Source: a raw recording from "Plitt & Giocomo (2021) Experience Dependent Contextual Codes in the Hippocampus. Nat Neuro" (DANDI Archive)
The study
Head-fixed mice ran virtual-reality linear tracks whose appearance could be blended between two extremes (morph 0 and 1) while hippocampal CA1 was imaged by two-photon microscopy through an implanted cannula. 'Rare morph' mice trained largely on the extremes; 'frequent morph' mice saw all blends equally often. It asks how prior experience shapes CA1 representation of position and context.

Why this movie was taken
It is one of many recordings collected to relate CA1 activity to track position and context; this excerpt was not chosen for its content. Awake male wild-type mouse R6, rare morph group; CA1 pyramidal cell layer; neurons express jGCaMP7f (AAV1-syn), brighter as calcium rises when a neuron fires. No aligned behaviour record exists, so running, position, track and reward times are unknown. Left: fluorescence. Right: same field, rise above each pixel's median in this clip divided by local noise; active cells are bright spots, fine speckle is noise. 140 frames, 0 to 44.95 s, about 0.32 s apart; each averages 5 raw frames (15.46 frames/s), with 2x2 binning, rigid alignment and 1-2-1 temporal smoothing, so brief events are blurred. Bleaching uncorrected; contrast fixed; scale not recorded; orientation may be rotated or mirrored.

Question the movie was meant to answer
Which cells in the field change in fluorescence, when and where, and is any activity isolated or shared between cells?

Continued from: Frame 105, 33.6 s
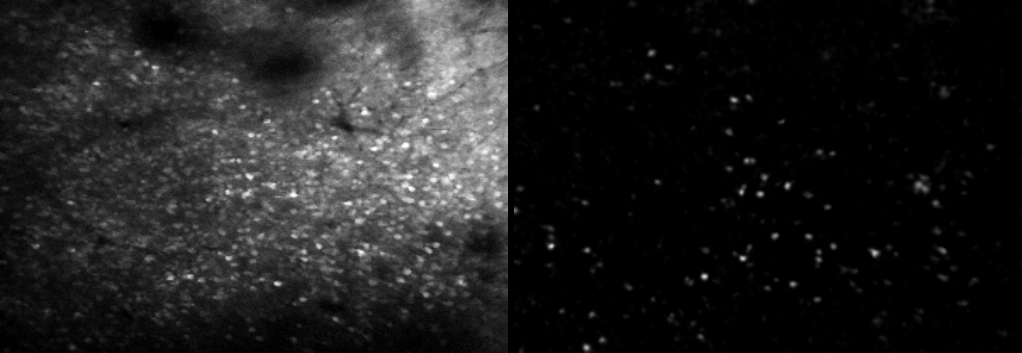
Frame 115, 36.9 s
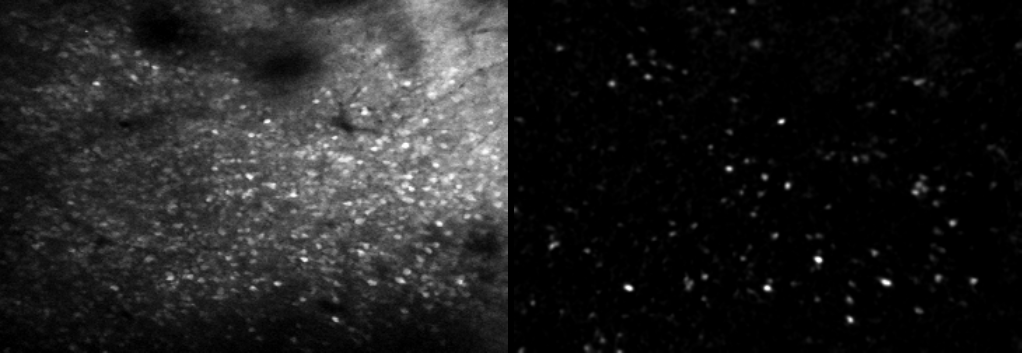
CA1 shifts its activity into a new set of stronger cells: most of the set active at 33.6 s loses calcium while a staggered group of about the same number fires harder. An elongated lower-layer soma, not evident at 33.6 s, appears at 34.3 s, is very bright by 35.2 s and dims only slightly by 36.9 s, fitting a burst with some continued spiking. A separate lower-layer cell and one far across the layer start at about the same time and climb more slowly. An isolated upper mid-layer neuron also climbs from faint to bright.

In a stacked trio, the middle spot surges by 35.2 s as its flanking spots fade, suggesting separate neurons firing independently. The diffuse mid-layer patch resolves into compact spots that dim unevenly, favouring adjoining cells over neuropil or focus change.

Recruitment continues late: a lower-margin cell emerges around 36 s and strengthens, and mid-layer cells step up by 36.9 s, each largely alone. The lower-margin cell sits exactly where the isolated neuron dominated the field at 3.6 s and was silent from about 11 to 27 s, so it is almost certainly the same neuron firing again. It returns after the cells of the clip's first seconds did, the order in which they first fired.

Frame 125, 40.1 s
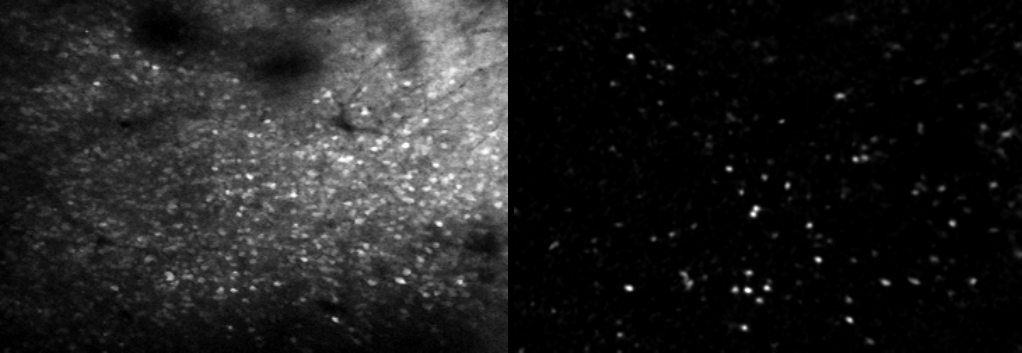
CA1 recruits a compact lower-layer group while the strong cells of 36.9 s lose calcium. Beside one already active neuron, three small neighbours are faint by about 37.8 s, clear at 38.5 s and bright by 39.1 s, as the older cell stays fairly steady. A touching pair farther up becomes clear at 38.5 s, climbs sharply by 39.1 s and holds; it could be two neurons or parts of one cell. These nearly matched onsets make this one of the clearer cases of locally shared activity.

Chance alone is now less likely, because the overlap repeats: two of the three small neighbours are the lower-layer cells that rose and fell together around 5 s, and the mid- to upper-layer cells active then include one that peaks again at 39.5 s. A shared place field or trial phase is a natural candidate. Anatomical closeness need not be the reason; in freely moving mice, neighbouring CA1 place cells were no more alike in their fields than distant ones (PMC12933062).

A separate neuron nearby peaks around 39.1 to 39.5 s and then fades, fitting a short burst. The lower-margin cell dims until about 38.2 s, rebrightens by 39.1 s and falls again, so it probably fired anew.

The elongated soma decays steadily while its elongated neighbour strengthens, suggesting separate firing. By 40.1 s, isolated upper mid-layer and lower-margin cells also stand out, as the earlier upper mid-layer cell nears its median.

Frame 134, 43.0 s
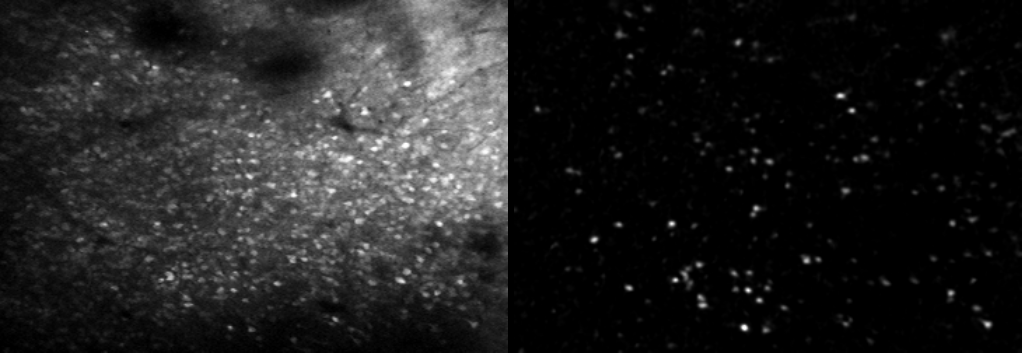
CA1 recruits a new local group beside the one now decaying. Most of the compact lower-layer group dims gradually by 43.0 s, but one member strengthens to about 41.1 s first, so even this shared event had staggered firing. In the touching pair above it, one spot fades faster than the other, which favours two neurons over parts of one cell.

Around a nearby irregular cluster that changes little, one cell strengthens through 42.0 s, two touching spots emerge together at 41.4 s and climb, and another cell surges from faint at 42.0 s to bright by 43.0 s. The two touching spots and the strengthening cell occupy the same places as members of the lower-layer group that lit up together at 8.4 to 8.7 s, so this is probably the same group firing together a second time. Common drive tied to place or trial phase explains that better than chance.

Two separate lower-layer neurons also climb from 42.0 s, as a diffuse soma brightens beside a fading neighbour. Farther off, a lower-margin cell rises from 41.4 s, and an upper-layer neuron strengthens as its neighbour appears around 42.0 s, so recruitment extends beyond the cluster. The diffuse soma and the lower-margin cell were also among those bright at 8.7 s.

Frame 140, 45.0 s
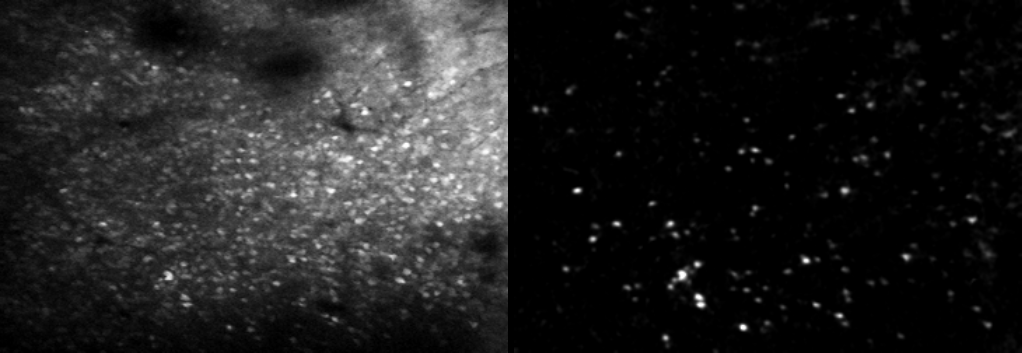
CA1 concentrates activity in one local group as the compact lower-layer group beside it keeps losing calcium. The irregular cluster, steady until 43.0 s, surges: its core brightens from about 43.3 s, is intense by 44.3 s and holds, while the flanking cell that was bright at 43.0 s fades, so at least two neurons are firing separately there. The two touching spots below climb over the same second and plateau. Their matched courses leave open two neurons or parts of one cell, but as they lit up with cells of this group near 8.7 s, shared drive is likelier than chance.

Recruitment is not purely local: a distant lower mid-layer neuron jumps from faint to bright by 43.7 s and stays high, while one lower-margin cell emerges by about 43.7 s and another from 44.3 s. The upper-layer neuron bright at 43.0 s decays. Late faint patches in the upper layer could be neuropil or a focus change.

Across the clip, activity moves through a succession of cell groups and then partly retraces it: sets active at about 0 to 1, 5 and 8.7 s return at about 33 to 34, 40 and 45 s, in the same order. That is what a second pass along the track would look like, though position is not recorded here. No single event engages the whole field.

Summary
CA1 pyramidal neurons integrate CA3 and entorhinal input under strong local inhibition, so few fire at once. Here jGCaMP7f showed scattered, changing groups of active cells, with most somata near their own medians at any moment. The initial set faded by 3.6 s as one isolated lower-layer neuron climbed. A scattered group brightened almost together at 7.4 to 8.7 s, and a broader one, about forty cells, at 9.4 to 11.0 s. The active set then kept renewing itself, with shared steps at 13.3 to 14.2 s and 15.2 to 15.8 s, and was largest at 16 to 17 s before shrinking by half or more to 20.4 s. About two dozen cells joined at 21 to 22 s. From 28.5 s the groups of the opening 9 s began to return, in their original order, ending with a compact lower-layer group at 38.5 to 39.1 s and an adjacent one at 41 to 45 s. Rises lasting a second or more probably reflect repeated spiking. Signals took typically about 3.5 s to halve, far longer than jGCaMP7f needs in slice boutons (PMC12045362), so firing probably tapered, although slow clearance in strongly labelled somata could contribute.

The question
The movie answers this well for which, when and where. Fluorescence changes in many individual somata across the layer, with both isolated and shared activity. The clearest isolated example is the lower-layer neuron at 3.6 s. Shared activity is clearest at 7.4 to 8.7, 9.4 to 11.0, 13.3 to 14.2, 15.2 to 15.8 and 21 to 22 s, each among roughly 25 to 45 scattered cells, and at 38.5 to 39.1 s and 41 to 45 s among close neighbours. Neighbours also diverge, as at 22.0 to 24.6 s. No event engages the whole field. Smoothing hides fine timing, common input cannot be told from shared tuning, and some faint patches are probably motion or focus change. Position and context coding cannot be judged directly.

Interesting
1. The population repeats itself. Activity at 0 to 9 s matches that at about 31 to 45 s at a lag of about 34 s, in the same order and in every half of the field tested; scrambling which cell is which removes the match. In another recording of this mouse a similar band appears at 37.5 s, close to the 37.1 s between its lap starts, and CA1 place cells are known to fire in sequence along a track (PMC5557927). A second lap is the likeliest cause. Confidence in the repeat is high; in laps, moderate. Aligned position over many laps would test it.

2. Two compact neighbouring groups (38.5 to 45.0 s) include cells that had fired together at 5 and 8.7 s, so chance is unlikely, though light spilling between touching cells may add to the overlap. Shared fields are likelier than local wiring, since other work found neighbouring place cells no more alike than distant ones (PMC12933062). Confidence is moderate. Neuropil-corrected traces and interneuron imaging would test it.

3. A soma and its process brightened together (15.2 to 15.8 s) as some thirty other cells rose. A spot at the process's far end rose too, dipped, then climbed as soma and process faded (17.1 to 18.8 s). A second neuron is likelier than a local dendritic event; confidence is moderate. Sparse labelling and fast volumetric imaging would decide.

